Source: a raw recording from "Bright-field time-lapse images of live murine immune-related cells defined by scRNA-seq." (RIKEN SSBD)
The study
The depositors filmed single live mouse cells in bright field, then isolated each with an automated cell picker and assigned its type by single-cell RNA sequencing. One set covers three cell lines (T cell, leukemia, hematopoietic progenitor); the other covers primary peripheral blood mononuclear cells (CD4+ T, CD8+ T and B cells).

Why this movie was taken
It is one recording of many in a collection linking label-free images of single cells to sequencing-defined types; it was not chosen for a particular event and may be uneventful. It shows one primary B cell. No treatment, stimulus or control is recorded; medium, temperature and substrate are unknown. Imaging was greyscale transmitted light, Nikon Ti2-E, 20x objective, one focal plane; brightness is optical contrast and depends on focus, not a reporter. There are 30 frames, 1 min apart, 0 to 29 min. The field is a 32 x 32 µm crop, enlarged 4x (0.08 µm per pixel as shown), with fixed contrast and no frames dropped or averaged. The crop appears re-centred on the cell in each frame (inferred), so travel across the dish cannot be read. Any other cell in view is of unknown type.

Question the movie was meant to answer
What do the outline, size, internal texture and optical contrast of this B cell look like over 29 min, and do they change?

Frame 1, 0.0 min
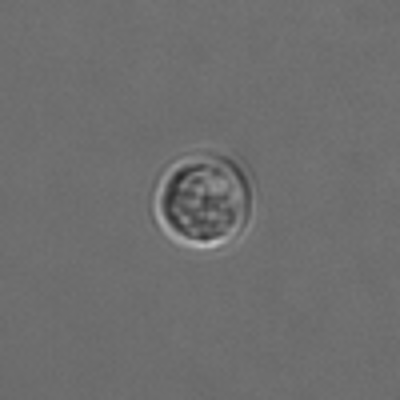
The cell is a mouse B lymphocyte from blood, typed afterwards by sequencing, and it is sitting rounded and unpolarised with an apparently intact surface. Circulating B cells are mostly quiescent: a nucleus packed with condensed chromatin nearly fills the cell, leaving a thin shell of cytoplasm with a few mitochondria and little secretory machinery. Under the membrane, a cortical actin network anchored by ERM proteins holds the cell round and carries short microvilli, too fine to resolve here. Antigen or chemokine can remodel that cortex within minutes into ruffles, a spreading contact or a leading edge with a trailing uropod, but no such stimulus is recorded.

The cell measures roughly 7 to 8 µm across including its refractive rim, consistent with a small, unactivated lymphocyte. Its outline is smooth and nearly circular, without blebs or protrusions, so cortical tension is probably about even all round. The mottled interior probably reflects clumped chromatin overlapped by organelles, though without a label, and with focus shaping contrast, the nuclear boundary cannot be assigned. The wider pale margin along one side may be cytoplasm beside an off-centre nucleus, or a tilt in the optics.

The following minutes test whether this unprovoked cell keeps its shape, volume and internal arrangement, or polarises, swells or deteriorates.

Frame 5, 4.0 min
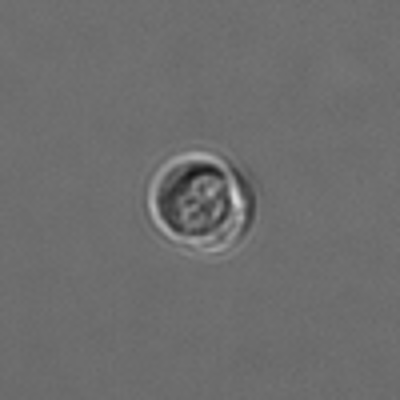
The B cell's surface is active: within three minutes it twice carries a thin lobe on its lower-right side, with a compact form between. A folded margin stands out below and to the right at 2 min, reaching about 1.4 µm beyond the rim of the dense body and lengthening the cell to about 8.5 µm; the cell is compact and nearly circular at 3 min; by 4 min a broader translucent crescent, centred more to the right, reaches about 1.6 µm out and widens the cell to about 8.5 µm again. This fits local actin polymerisation, or cortical weakening that lets cytoplasm in, followed by myosin-driven retraction; bright field cannot separate these. Unstimulated cells of a mouse B-lymphoma line also ruffle constitutively [PMC11502673], so no antigen is needed to explain it. The cell rolling, so that a fixed cap turns in and out of view, would look similar.

Because the pale margin vanishes and returns, a fixed optical tilt, offered earlier, is unlikely to explain it. The dense body, probably mostly nucleus, sits opposite the crescent, but its mottling changes every minute, so reorientation or focus may contribute. Two brief lobes are not yet stable polarity, and the wider outline need not mean swelling.

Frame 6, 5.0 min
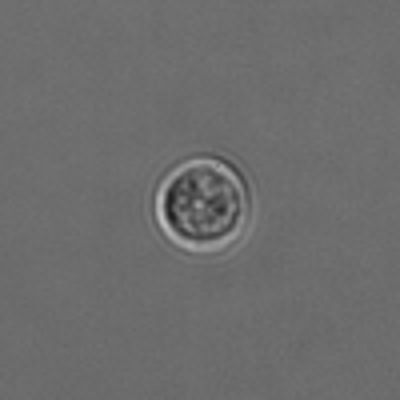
The B cell has taken the lobe back, or turned it out of view, within one minute. The folded crescent beside the dense body is gone, the outline is again nearly circular, and the width falls from about 8.5 to 7.7 µm. So quick a return suggests that the 4 min widening was cytoplasm and membrane shifted to one side, not swelling, and it argues against a settled front-rear axis. Actomyosin contraction under the membrane probably drew the lobe in, as in other blebbing or ruffling cells, though no motor or filament is visible here.

Retraction may be incomplete: a thin dark margin and a small notch in the rim remain on the upper part of the same flank. The dense body now fills the outline almost concentrically, and its mottling is rearranged around a small bright spot. Chromatin is unlikely to reorganise that completely in a minute, so cell rotation, organelle movement or a focus change probably contributes, and rolling remains a live alternative to retraction.

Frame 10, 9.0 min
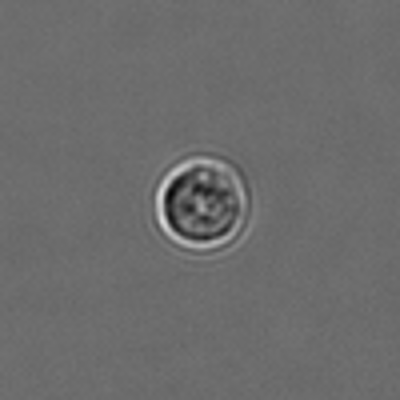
The B cell holds its compact, round form over these four minutes, so neither the lobe seen at 2 min nor the larger one at 4 min has recurred and no front-rear axis has formed. Its width stays near 7.3 to 7.5 µm, with no sign of swelling or blebbing.

The flank that carried the lobes settles more slowly: a flattened facet with a dark margin persists on its upper part at 6 and 7 min, then fades by 8 to 9 min. The cortex there is perhaps regaining even tension as actin reassembles under the membrane. Because the facet and the dark material near the rim stay on the same sides while the inner mottling keeps changing, free tumbling of the whole cell looks less likely here; organelle movement, nuclear turning or focus drift could rearrange the interior instead.

By 9 min a paler zone with a bright spot lies beside the dense body on this flank, possibly cytoplasm, but one frame cannot show a new protrusion.

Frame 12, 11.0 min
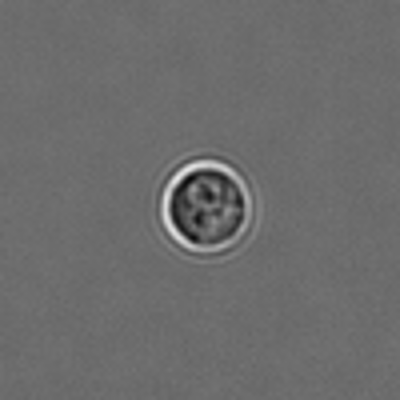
The B cell rounds up further and ends this interval with one of its most even surfaces since the start, so its cortex is probably under nearly uniform tension. The pale zone beside the dense body at 9 min is gone by 10 min, leaving only a slight kink in the upper rim, and by 11 min the outline is smooth and nearly circular. That zone therefore did not grow into another lobe; a small pocket of cytoplasm may have been drawn back, or a fixed one turned out of view.

The rim's contrast is now about twice that of the first frame. A cell that has lost its thin flank and become more spherical would refract light more strongly at its edge, but a gradual change of focus would do the same. The width is about 7.1 to 7.4 µm, a difference too small to separate from focus, so volume loss cannot be claimed. The interior rearranges again, from fine mottling to a few coarse dark patches by 11 min. Wholesale chromatin remodelling is unlikely in two minutes; nuclear turning, organelle movement or a focal shift is more plausible. With the old flank no longer marked, whole-cell rolling is again hard to exclude.

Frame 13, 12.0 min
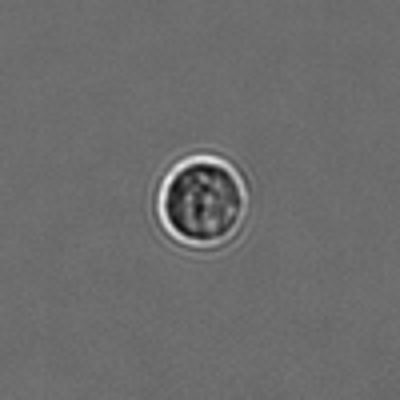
The B cell keeps its shape and size over this minute, about 7.1 µm wide and 7.5 µm tall, as at 11 min. Its cortex is therefore probably still under nearly even tension, with no lobe or front-rear axis. The rim is slightly angular on the right flank, too slight a change to call a new protrusion.

The interior changes more than the surface, but perhaps not completely. Two dark patches, one above and one below the centre, may be the same pair seen at 11 min, with the lower one now nearer the middle by roughly half a micrometre or more. If so, the contents shifted modestly, as organelle movement or a small nuclear turn would allow, and the cell did not roll far. Small bright spots also appear between and beside the patches; these could be organelles or dense chromatin seen at a slightly different focus. One pair of frames cannot establish that the patches are the same structures.

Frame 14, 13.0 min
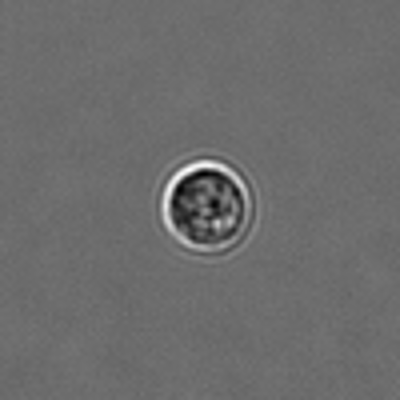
The B cell keeps its round, compact form while its contents go on shifting. The outline still measures about 7.1 by 7.5 µm, so there is no sign of swelling, shrinkage or a front-rear axis. The slight angle on the right flank has smoothed out and a shallow flattening appears at the lower left. Small, moving irregularities like these would fit minor local adjustments of cortical tension, but they are close to the limit of what this focus can show.

The two dark patches at 11 and 12 min do not carry over as a pair. One dark spot now lies right of centre, about 1 µm from either, so my suggestion that they were lasting structures is weakened. Two bright spots in the lower right lie about half a micrometre from a pair at 12 min and closer together, but the rest of the pattern does not match, either in place or after a turn in the image plane. The likeness may therefore be chance; tilting of the cell, organelle movement or focus could each have replaced the pattern.

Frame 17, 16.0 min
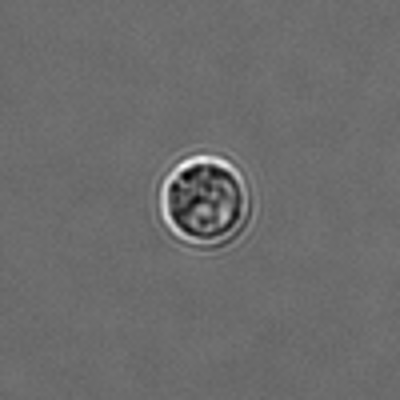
The B cell stays round and compact through 16 min, about 7.1 to 7.4 µm across, so it is still neither swelling nor polarising, and its cortex is probably holding nearly even tension. The only surface change is small: the lower-left margin is slightly angular at 15 min, and by 16 min a shallow notch lies on the upper left, with a pale gap between two dark spots just beneath it. This could be a local fold or dip in the cortex, or a fixed irregularity carried round as the cell turns; a single frame cannot decide.

The contents rearrange every minute. The two bright spots at 13 min give way to one at 14 min, which is lost as a distinct spot by 15 min, so they cannot be followed as lasting organelles. By 16 min a rounded pale area about 2 µm wide lies below the centre. It may be cytoplasm or less dense chromatin brought into view by turning or focus; nothing identifies it as a vacuole.

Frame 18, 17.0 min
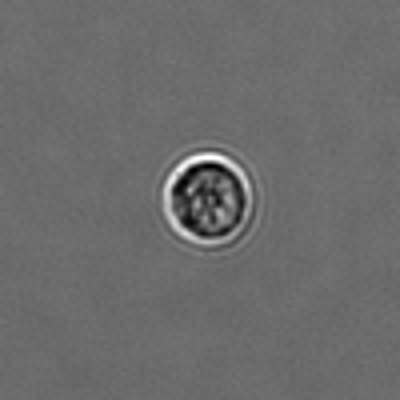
The B cell stays round and unpolarised, but the upper-left notch largely smooths out within a minute, leaving only a faint kink in the rim at about the same place. A small dip in the cortex relaxing as tension evens out would fit. Because the kink has not moved round the edge, a large turn in the image plane looks less likely, although tilting or focus could also soften it. The cell measures about 7.2 by 7.5 µm, within its earlier range, so it is not measurably swelling.

The rounded pale area seen at 16 min breaks up into smaller pale patches separated by dark strands, which argues against a stable vacuole. On the left flank, a greyish pocket between two dark patches, faintly present at 16 min, is now better outlined by a dark inner border. It may be cytoplasm beside the nucleus, but the outline does not bulge there, so it is not a new lobe.

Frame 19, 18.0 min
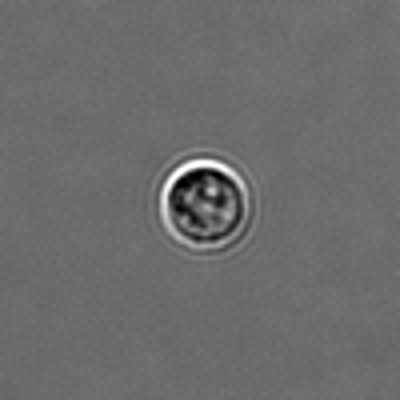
The B cell evens out its upper-left surface over this minute: the faint kink there is gone. A slight angularity now marks the lower margin, where a short segment of rim stands a little proud between two shallow corners. That could be a small local yielding of the cortex under internal pressure, but it is far smaller than the 4 min lobe and not yet a protrusion. The cell is about 7.1 by 7.3 µm, so it is neither swelling nor polarising.

Its contents change more. Fine strands give way to coarse patches, with one bright spot beneath the upper margin and a dark oblique band at the lower left. The greyish left pocket is no longer distinct, but a pale area now lies outside that band. The pocket may have been carried toward the lower left by a partial turn of the cell or its nucleus, although the match is uncertain. Tilting or focus could also produce this pattern, and chromatin remodelling this fast remains unlikely.

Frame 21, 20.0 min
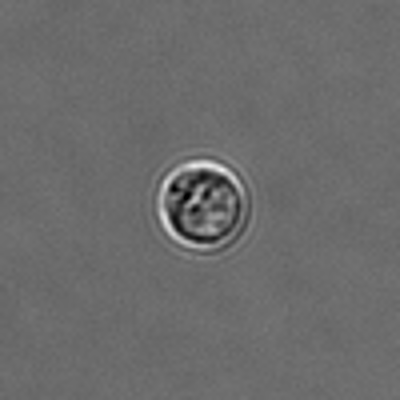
The B cell smooths its lower margin and stays round, about 7.1 µm across, so the small raised segment at 18 min did not grow into a protrusion. The segment is less distinct at 19 min and gone by 20 min, as expected if a minor local yielding of the cortex was pulled level again, though a slight tilt of the cell would also hide it. There is still no front-rear axis and no measurable swelling.

The contents rearrange twice, from coarse patches to fine, weaker mottling at 19 min, then to several dark spots around a greyish zone on the upper left by 20 min. That zone resembles the left-flank pocket of 17 min, and could be cytoplasm beside an off-centre nucleus coming back into view, but the match is unproven. The bright rim is also weaker at 20 min, so a focus change probably contributes. Turning or organelle movement remains more plausible than chromatin remodelling.

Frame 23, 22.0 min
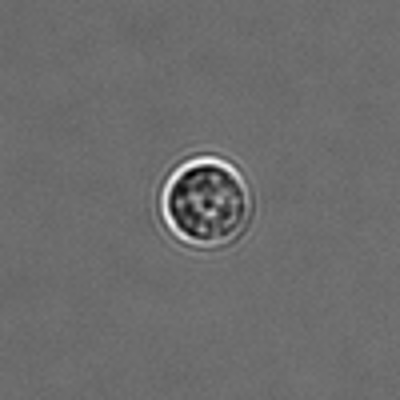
The B cell stays round, smooth and unpolarised, about 7.0 to 7.2 µm across, so its cortex probably still holds nearly even tension and its volume has not measurably changed. The greyish zone on the upper left at 20 min is gone by 21 min, replaced by dark material close to the rim, and no lobe forms there. If that zone was cytoplasm beside an off-centre nucleus, a turn of the cell or nucleus has hidden it.

The contents change again, to weak mottling at 21 min and then, by 22 min, to many small dark and pale patches around a dark central spot. Mouse lymphocyte nuclei are known to carry clumped heterochromatin, including compact chromocentres, so part of this mosaic may be chromatin seen at a favourable orientation or focus. Organelles lying above or below could contribute, and interference in a round cell can itself produce a central spot, so the pattern is not evidence of chromatin condensing.

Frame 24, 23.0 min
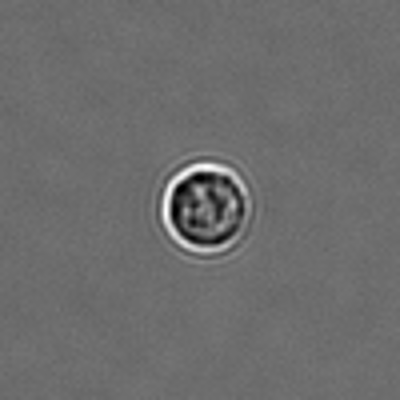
The B cell's surface loses some of its evenness over this minute, while its size stays at roughly 7.0 by 7.2 µm. The upper-left margin flattens into a short facet and a blunt corner appears on the upper right, but nothing bulges out, so the cell has not made a lobe or polarised. A slight local imbalance in cortical tension would fit. The facet lies near the notch of 16 to 17 min, perhaps a recurring soft spot, although a tilted view of a fixed irregularity would look similar.

The fine mosaic and dark central spot give way to a bent dark band right of centre, patches at the lower left and a thicker dark border below. That spot's disappearance weakens any reading of it as a fixed chromatin clump. A dark patch beneath the upper-left rim may persist from 22 min, which would argue against a large turn of the whole cell; organelle movement, nuclear turning or focus could alter the rest.

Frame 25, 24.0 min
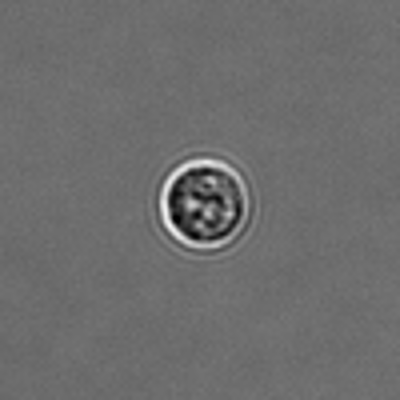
The B cell turns bodily within the image plane over this minute, by about 65° anticlockwise, while staying round, unpolarised and about 7.1 by 7.3 µm. The upper-left facet and its two flanking dark patches are now a shallow flattening on the lower-left margin with a dark patch beneath each end. The bent dark band right of centre has swung to a wavy band above the centre, and the thicker lower border has become a dark right margin. Turned back by that angle, the interior superimposes on the previous frame far better than unrelated views of this cell do, and the inner and outer parts need the same angle. Nucleus, surrounding cytoplasm and surface therefore probably moved together, rather than the nucleus turning inside a still cortex.

The match is not perfect, so some tilting, organelle movement or focus change probably accompanied the turn. A slackening of cortical tension on a new flank is no longer needed to explain the flattening. My 23 min argument against a large turn does not extend to this interval, and whole-cell turning can explain at least part of the minute-to-minute rearrangement. No motor is required: by calculation, thermal motion would turn a free 7 µm sphere in a watery medium by roughly 40° a minute about each axis, and fluid drift could add to that. How firmly this cell is attached is unknown.

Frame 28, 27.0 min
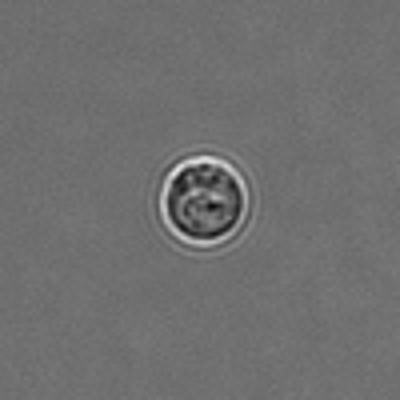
The B cell remains round and unpolarised, about 7.1 by 7.4 µm, while its small surface irregularities shift and settle. The lower-left flattening stays put through 25 min, and the interior pattern partly carries over with a shift of no more than about 15°, so the large turn of the previous minute did not continue. By 26 min that margin is rounder, and the upper margin is angular instead, with dark patches about 2.4 µm apart beneath it. By 27 min only a slight peak remains at the top, with no lobe. This time no turn in the image plane brings the interiors of 26 and 27 min into register, so tilting of the cell, a local change in cortical tension or focus is left to explain the change.

The contents pass through weak, then stronger mottling. By 27 min a pale arc separates dark spots in the upper third from a greyish zone about 4 µm wide containing a dark spot. This could be part of an off-centre nucleus beside organelle-rich cytoplasm, made visible by turning or focus, but it is too brief and unlabelled to identify; new compartment formation is unlikely.

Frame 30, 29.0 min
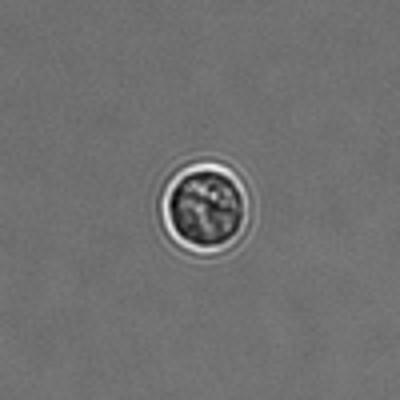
The B cell ends the recording round, smooth and unpolarised. The slight peak at the top is gone by 28 min and no lobe replaces it, so its cortex is probably again under nearly even tension. It measures about 6.9 by 7.3 µm, too close to recent values to claim shrinkage.

The pale arc and greyish zone of 27 min do not last, which weakens my suggestion that they marked an off-centre nucleus. At 28 min dark patches lie right of centre and a dark spot sits in a pale surround near the bottom; by 29 min an oblique dark band crosses the cell. Part of that band may continue the right-hand patches, but the rest matches poorly, as tilting, organelle movement or focus could explain.

Over 29 min, then, the cell showed two brief lobes on one side in the first five minutes, no lasting polarity, little change in the size of its dense body, an edge contrast that about doubled by 11 min and stayed high, and constantly changing internal texture. That fits an intact, resting lymphocyte, though bright field cannot prove quiescence or viability.

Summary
A resting B lymphocyte keeps itself round with a contractile actin cortex around a nucleus that nearly fills the cell. When the cortex yields or actin pushes locally, the surface can bulge; myosin and cortical repair can draw it back, within 1 to 2 min in blebbing cells [PMC4632591]. None of these molecules is visible here.

This cell began slightly asymmetric, with its dense body beside a pale margin (0 min). It carried a thin folded lobe on its lower-right side at 2 min, was compact at 3 min, and carried a larger one, centred more to the right, at 4 min, each time reaching about 8.5 µm in its longest extent. The second was lost by 5 min through retraction or by turning from view. A flattened facet lingered until about 8 min, and by 10 to 11 min the cell was almost evenly round. From then on it stayed near 7 µm across, with only small, brief notches, facets and corners (16 to 27 min), and ended smooth at 29 min. Its internal texture changed nearly every minute. Between 23 and 24 min the whole cell turned by about 65° in the image plane, carrying a surface facet with it. It never polarised, blebbed persistently or visibly deteriorated.

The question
The movie answers partly. Outline is clear: two brief lobes (2 and 4 min), then a stable, nearly circular shape. Size hardly changed: the rim of the dense body went from about 6.8 to 6.6 µm in diameter, about 3%. The larger fall in overall width after the first minutes therefore mostly reflects loss of the flank margin, not proven volume loss. A T cell from the same plate narrowed by about as much. Optical contrast changed most steadily: the rim's contrast about doubled by 11 min, peaked at 14 min and then stayed high with small swings. Rounding up or focus could do this. The brighter upper-left rim is probably illumination, since it did not turn with the cell at 24 min and a cell from the same plate has a similar bright side. Texture changed constantly, but one unlabelled plane cannot show why in most minutes.

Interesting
1. The surface was most irregular in the first 9 min. The cell may have been recovering from handling or settling on the substrate; spontaneous activity is as possible, since unstimulated cells of a mouse B-lymphoma line ruffle constitutively [PMC11502673] and two other B cells in this collection keep changing shape. Confidence in any cause is low. Compare freshly plated with rested B cells, adding LifeAct imaging, a myosin inhibitor and volume measurement.

2. The interior rearranged every minute inside a steady outline, and the turn at 23 to 24 min makes whole-cell tumbling a leading explanation. By calculation, thermal motion alone would turn a free cell of this size by roughly 40° a minute about each axis, and other round lymphocytes in the collection rearrange as completely. Only that one turn is clearly measured; tilts out of the plane, nuclear turning, organelle movement and focus remain possible elsewhere. Image faster in z-stacks with labelled DNA and surface beads: beads moving with DNA would mean rolling, DNA moving alone would mean nuclear turning, and tethered fixed cells would show the share due to focus.

3. The upper-left margin was notched at 16 to 17 min and flattened at 23 min. It could be a weaker cortical patch, but because the facet moved round with the cell at 24 min, a repeated position need not mean the same patch, and confidence is very low. Long recordings of actin, ERM proteins and a surface landmark would show whether one patch recurs.

